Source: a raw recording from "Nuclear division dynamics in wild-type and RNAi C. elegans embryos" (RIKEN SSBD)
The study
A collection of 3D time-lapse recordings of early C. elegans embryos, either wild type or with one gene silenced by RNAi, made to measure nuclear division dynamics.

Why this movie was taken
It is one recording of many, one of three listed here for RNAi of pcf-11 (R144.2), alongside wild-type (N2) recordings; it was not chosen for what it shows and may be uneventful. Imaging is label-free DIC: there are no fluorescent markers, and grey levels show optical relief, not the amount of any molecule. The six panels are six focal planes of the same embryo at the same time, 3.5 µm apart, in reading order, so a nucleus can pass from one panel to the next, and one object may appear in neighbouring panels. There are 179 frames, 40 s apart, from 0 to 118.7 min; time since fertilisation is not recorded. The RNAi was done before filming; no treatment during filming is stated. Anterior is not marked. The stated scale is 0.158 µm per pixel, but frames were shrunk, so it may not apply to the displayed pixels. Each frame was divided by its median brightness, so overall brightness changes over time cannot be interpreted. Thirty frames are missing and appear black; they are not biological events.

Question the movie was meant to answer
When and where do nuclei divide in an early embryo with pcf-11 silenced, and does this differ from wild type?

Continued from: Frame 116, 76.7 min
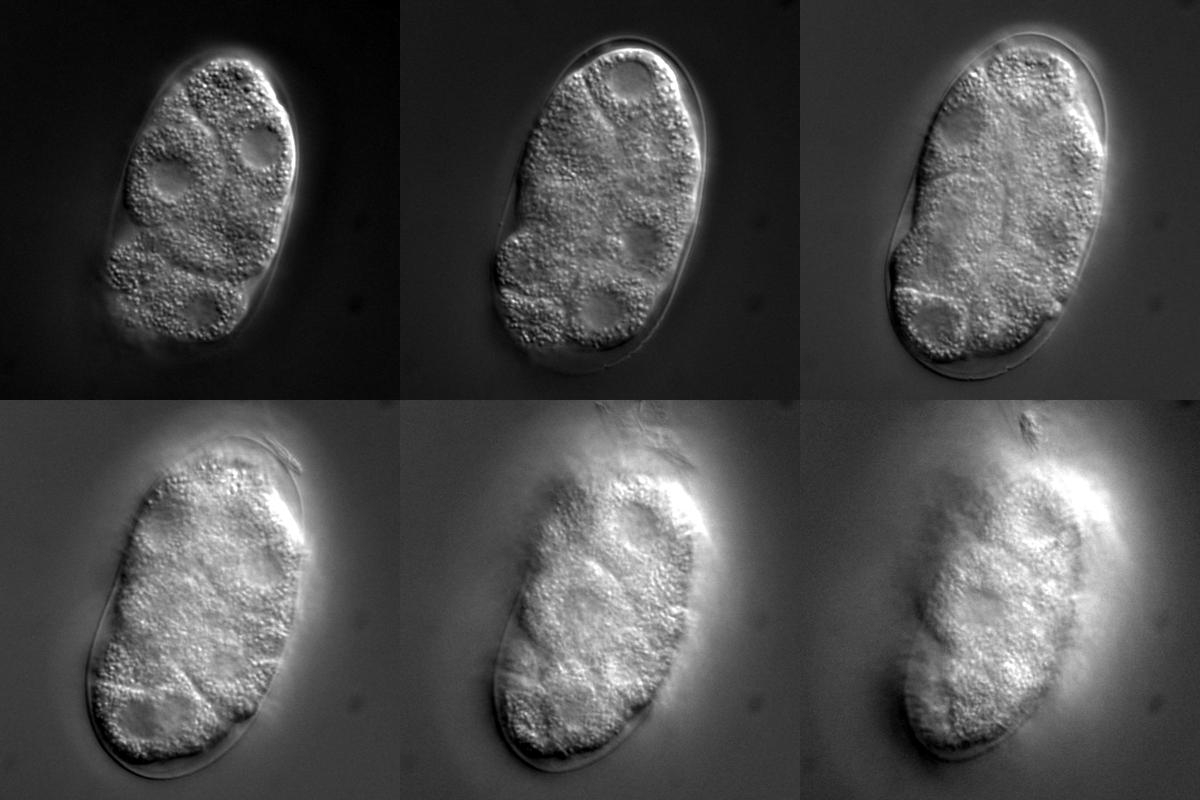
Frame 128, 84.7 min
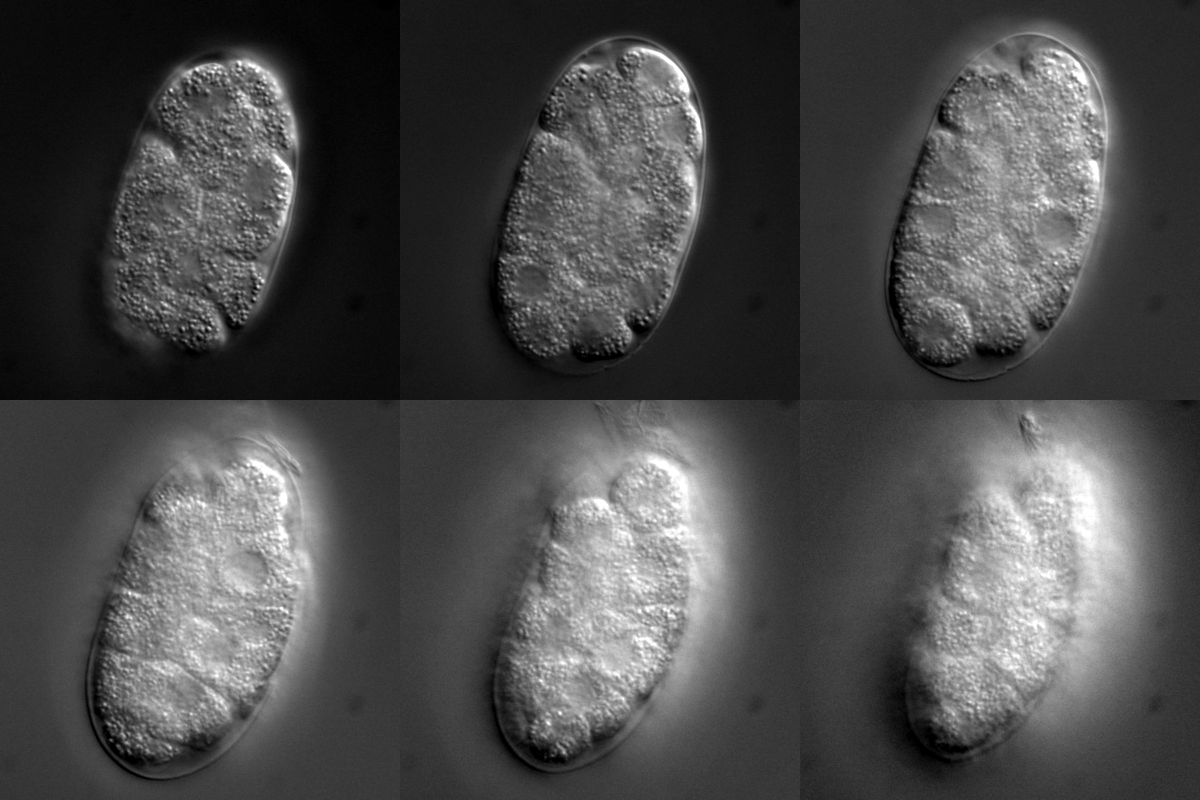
The eight AB cells enter their next mitosis nearly together, again ahead of the newly divided MS, E and C daughters. Their nuclei are large and smooth through about 80.7 min, blur by 82.0 min and are mostly gone by 83.4 min. By 84.7 min the anterior surface breaks into rounded domes with sharp notches, probably mitotic rounding plus early furrows. Completed cytokinesis is not resolved there. The gap from the last AB breakdown is about 17–23 min, so the cycle is similar or slightly longer, without arrest despite pcf-11 RNAi.

C finishes dividing on the dorsal-posterior side: a boundary separates its two daughters by 78.0 min, the notch fills in, and both have crisp nuclei by 83.4–84.7 min. The MS pair on the ventral flank and Ea and Ep deeper toward the posterior also keep intact nuclei while AB divides.

Two cells act at the posterior pole. An AB descendant there loses its clear nucleus by about 83.4 min, and a cleft sets off one small daughter at 84.0–84.7 min. Beside it, P3 loses its clear nucleus between 80.7 and 82 min and probably divides through the depth of the stack, since yolk-rich rounded cell bodies lie in both an upper and a deep plane by 84.7 min. These would be D and P4, though the furrow itself is hidden.

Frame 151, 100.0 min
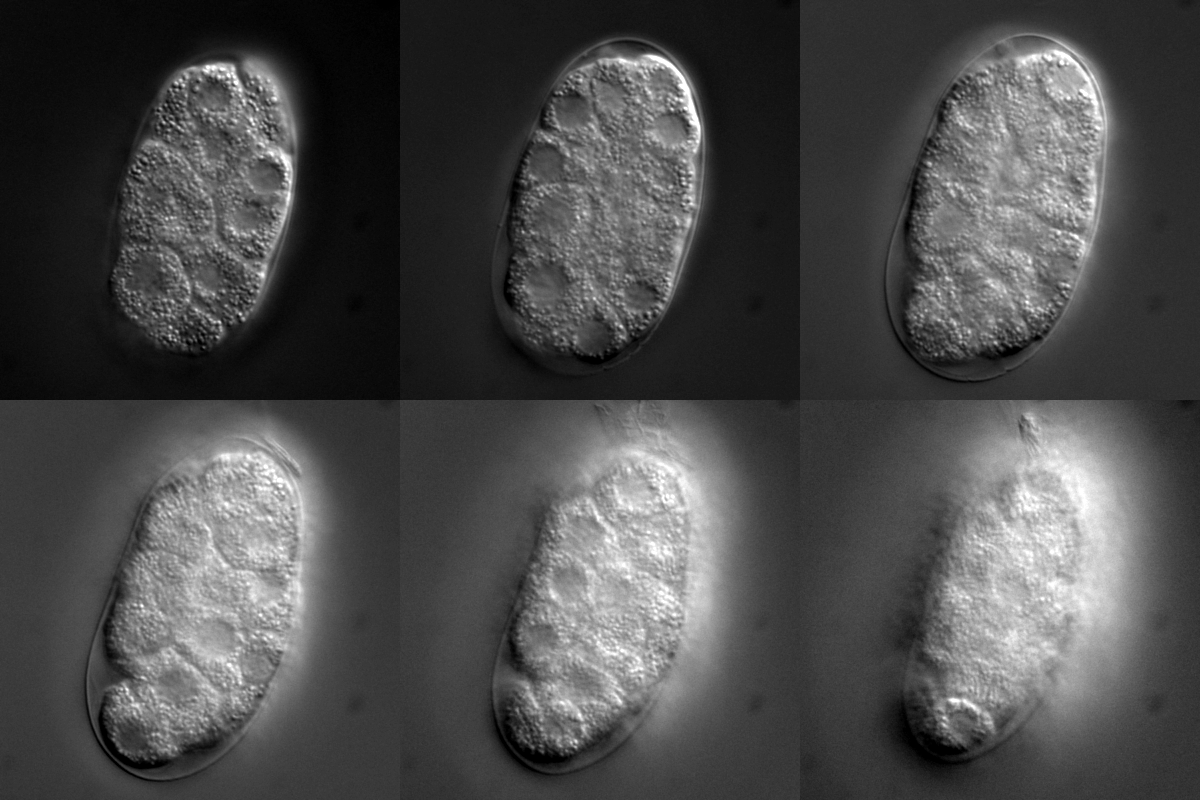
The AB lineage finishes dividing and returns to interphase, and the slower MS and C lineages now take their turn while Ea and Ep wait. AB nuclei start to re-form by 87.4 min, several are clear by 90.0 min, and small smooth ones line the anterior surface at 100.0 min, fitting about 16 AB cells, though I cannot count them all.

The MS daughters keep nuclei on the ventral flank until about 90–91 min and lose them by 92.7–93.4 min; notches indent that flank by 94.7 min and a boundary crosses it by 100.0 min, so they have probably divided, some 23 min after MS itself. On the dorsal side, the anterior C daughter has lost its sharp nucleus by 100.0 min and rounds around a diffuse yolk-poor area, probably entering mitosis, while its posterior sister keeps a large nucleus.

Ea and Ep keep large nuclei side by side in the deep posterior half throughout. They have not divided with or soon after the MS daughters, which argues against the loss of their lengthened cycle; that cycle depends on zygotic expression of the mitotic brake WEE-1.1 in E (PMC4152275).

A yolk-rich cell at the posterior pole, probably P4, shows a crisp nucleus in the deepest plane, and the dorsal-posterior eggshell gap widens as its neighbours rearrange. Gastrulation could be beginning ventrally, but ingression is not yet clear.

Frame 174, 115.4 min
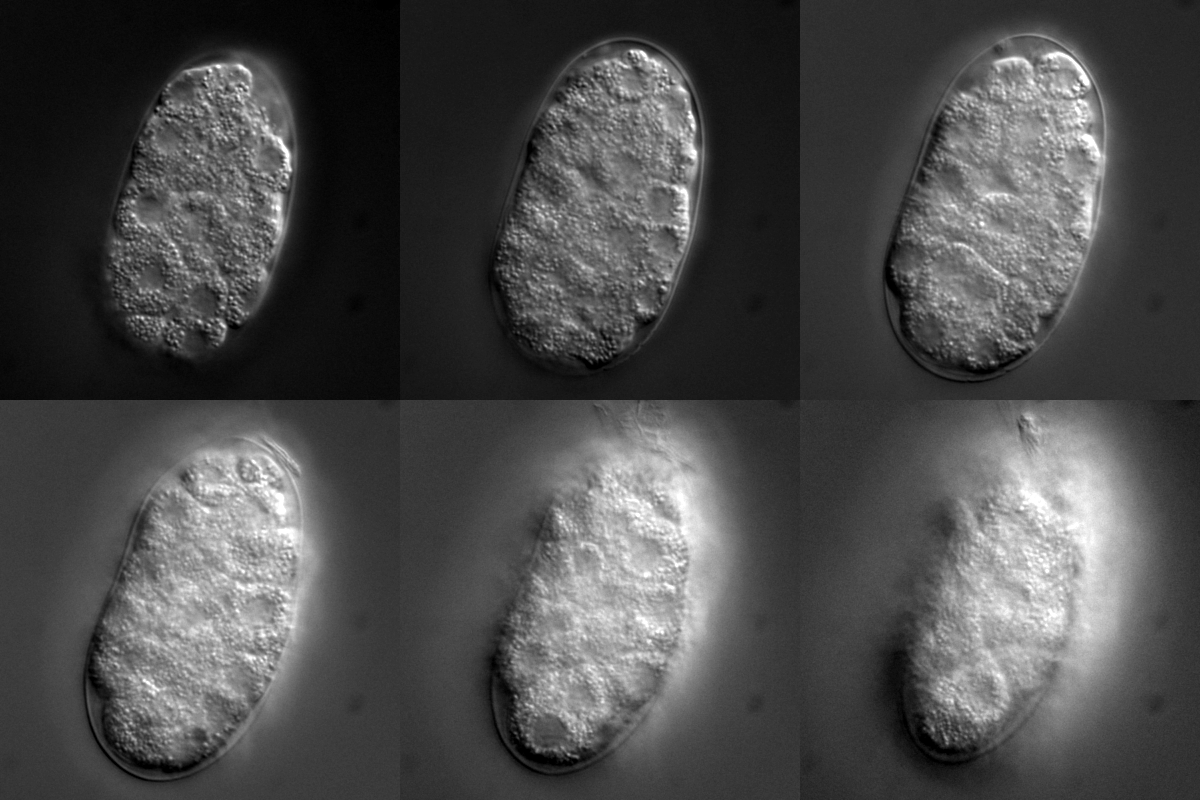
Ea and Ep, the gut precursors, sink inside and enter mitosis only after another near-synchronous AB division. Several AB nuclei are still smooth at 105.4 min and mostly gone by 110.0 min. The anterior and dorsal surfaces then break into small domes, some holding small nuclei by 115.4 min, so at least some cells have probably divided, heading for about 32 AB cells. The gap since the last AB breakdown, roughly 22–29 min, is longer than before, as expected when cycles slow in wild type. Meanwhile the C daughters probably complete their division by about 104 min on the dorsal side, where the eggshell gap then narrows.

Ea and Ep can be followed from E's division. By 104–107 min small nucleated cells lie between Ea and the ventral eggshell, and by 110.0–112.7 min both cells have large, crisp nuclei in the interior. In wild type they internalise ventrally from the 26-cell stage (PMC3583717), in part by apical constriction. Ea loses its outline by 114.0 min and Ep by 115.4 min.

Their cycle, breakdown to breakdown, is therefore about 42–44 min, against about 23 min for the MS daughters. Wild-type values are about 42 and 22–24 min, whereas embryos lacking WEE-1.1 shorten the E-daughter cycle to 32 min (PMC4152275). The zygotically controlled delay and internalisation of the E daughters thus look preserved after pcf-11 RNAi.

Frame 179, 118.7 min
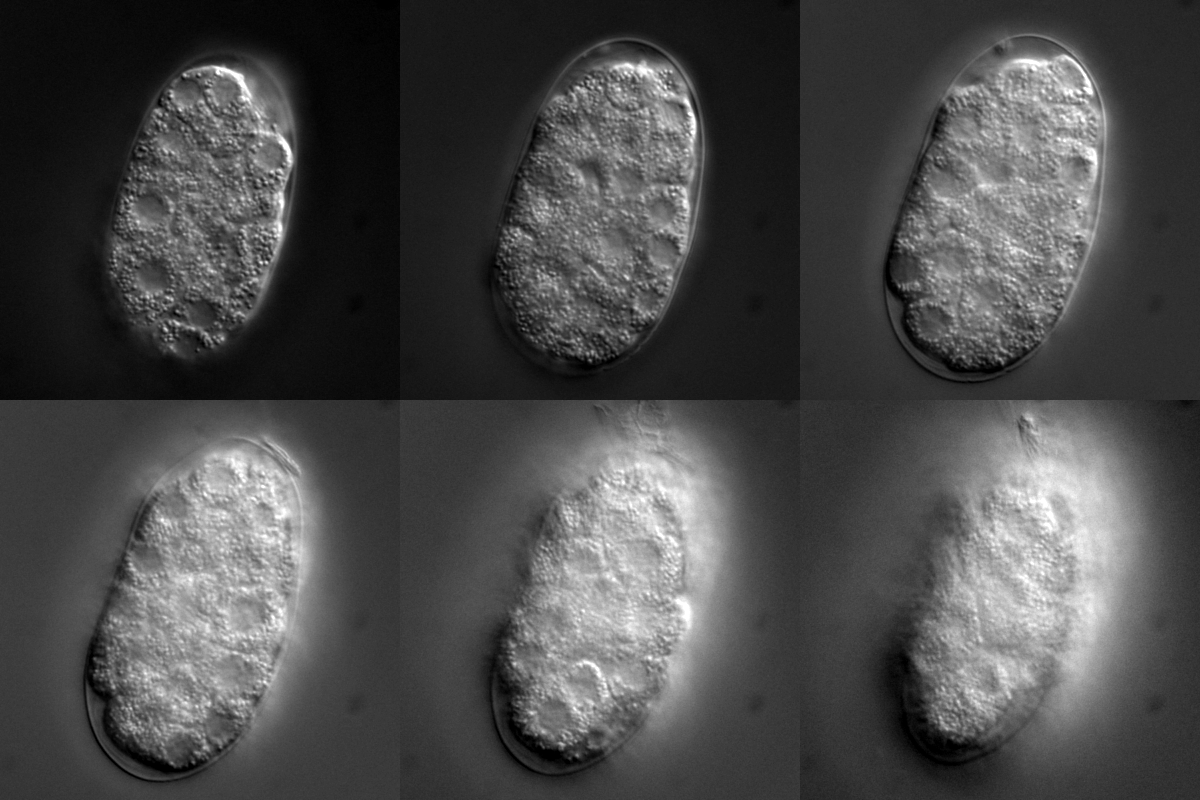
The AB-derived cells finish leaving mitosis and re-enter interphase, completing the round seen at 115.4 min. Their new nuclei, small and vague at first, become round, smooth-edged discs over the next two to three minutes as envelopes close and nuclei import protein and swell; by 118.7 min several are clear on the near surface and along one flank. The anterior domes flatten and the cell sheet draws back from the anterior eggshell, probably as mitotic tension falls and cells re-adhere.

Ep, in the interior, regains no sharp nucleus and its curved boundary fades, and Ea's clear nucleus has not returned in its place, consistent with mitosis in both; no furrow is resolved. Dorsally near the posterior pole, a notch deepens beside a small nucleated cell, from division or rearrangement. One deep posterior nucleus, probably P4's, stays crisp; its neighbour nearer the pole, possibly D, blurs by 118.7 min, through early mitosis or a focus shift.

The recording ends with the embryo still dividing asynchronously by lineage. pcf-11 RNAi disturbs neither division order nor E-daughter timing here, though knockdown is unverified.

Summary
Maternally supplied machinery probably drives most of these early divisions: cortical polarity and spindle pulling make cells unequal, and each lineage then keeps its own cycle. At 0.0 min the zygote was in pseudocleavage with separated pronuclei, which met posteriorly by 4.0 min, then centred and turned. Envelope breakdown fell between 7.3 and 8.7 min, the furrow began at 12.0–12.7 min, and a boundary separated larger AB from smaller P1 by 14.7 min. AB entered mitosis before P1, giving four cells by 32.0 min. ABa and ABp lost their envelopes together at about 44 min, EMS followed by 49.3 min and P2 divided last, giving eight cells by about 55 min. Later AB rounds began at 60.0–63.4, 80.7–83.4 and 105.4–110.0 min. Between them MS broke down its envelope at about 68–70 min, E at 71, C at 75.4–76.7 and P3 probably at 81–84 min; the MS daughters divided at about 91–95 min. The E daughters moved inside and entered mitosis only at 113–115 min. Cells rounded in mitosis, then flattened against neighbours, probably as cortical tension fell and adhesion spread.

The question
The movie answers much of this. Order and place are wild-type-like: unequal first cleavage, AB before P1, ABa/ABp then EMS then P2, and later AB then MS, E, C and P3. The E daughters' cycle lasted about 42–44 min and the MS daughters' about 23, matching published wild-type values of about 42 and 22–24 min (PMC4152275), so the premature E division that follows loss of zygotic control is absent. Pace differs: AB breakdown to ABa/ABp breakdown took about 18 min here and about 17 in a second pcf-11 embryo filmed the same day, but 13–14 min in three wild-type recordings. Whether pcf-11 loss causes that is unanswered, because temperature and knockdown are unknown and the wild-type and RNAi embryos come from different filming sessions. Missing frames blur intervals by a minute or more.

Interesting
1. ABp's nucleus travelled past mid-cell to the presumed dorsal surface by 36.0 min, stayed until 38.0 and had returned by 42.0 min, just before mitosis. Centrosome positioning by cortical dynein, or cell shape change, could cause this. The movement is certain, its cause not. Tracking centrosomes and histones in wild type and RNAi, with mild dynein depletion, would test it.

2. The AB cycle was about a third longer in two pcf-11 embryos than in three wild-type ones. Slow maternal supply of cell-cycle proteins is possible, but so is a cooler room. The difference is fairly certain, the pcf-11 link weak. Filming both genotypes side by side at one controlled temperature, with measured knockdown, would decide.

3. Ea and Ep kept large nuclei for about 40 min, sank inside and entered mitosis after the AB cells. This lengthened cycle needs zygotic WEE-1.1 expression in E, so that transcription probably still works; either pcf-11 is dispensable for it or the knockdown was weak. Identity rests on following the cells in label-free images with some missing frames. Histone lineage tracing with an end-1 or elt-2 reporter, plus measured pcf-11 mRNA, would separate these.

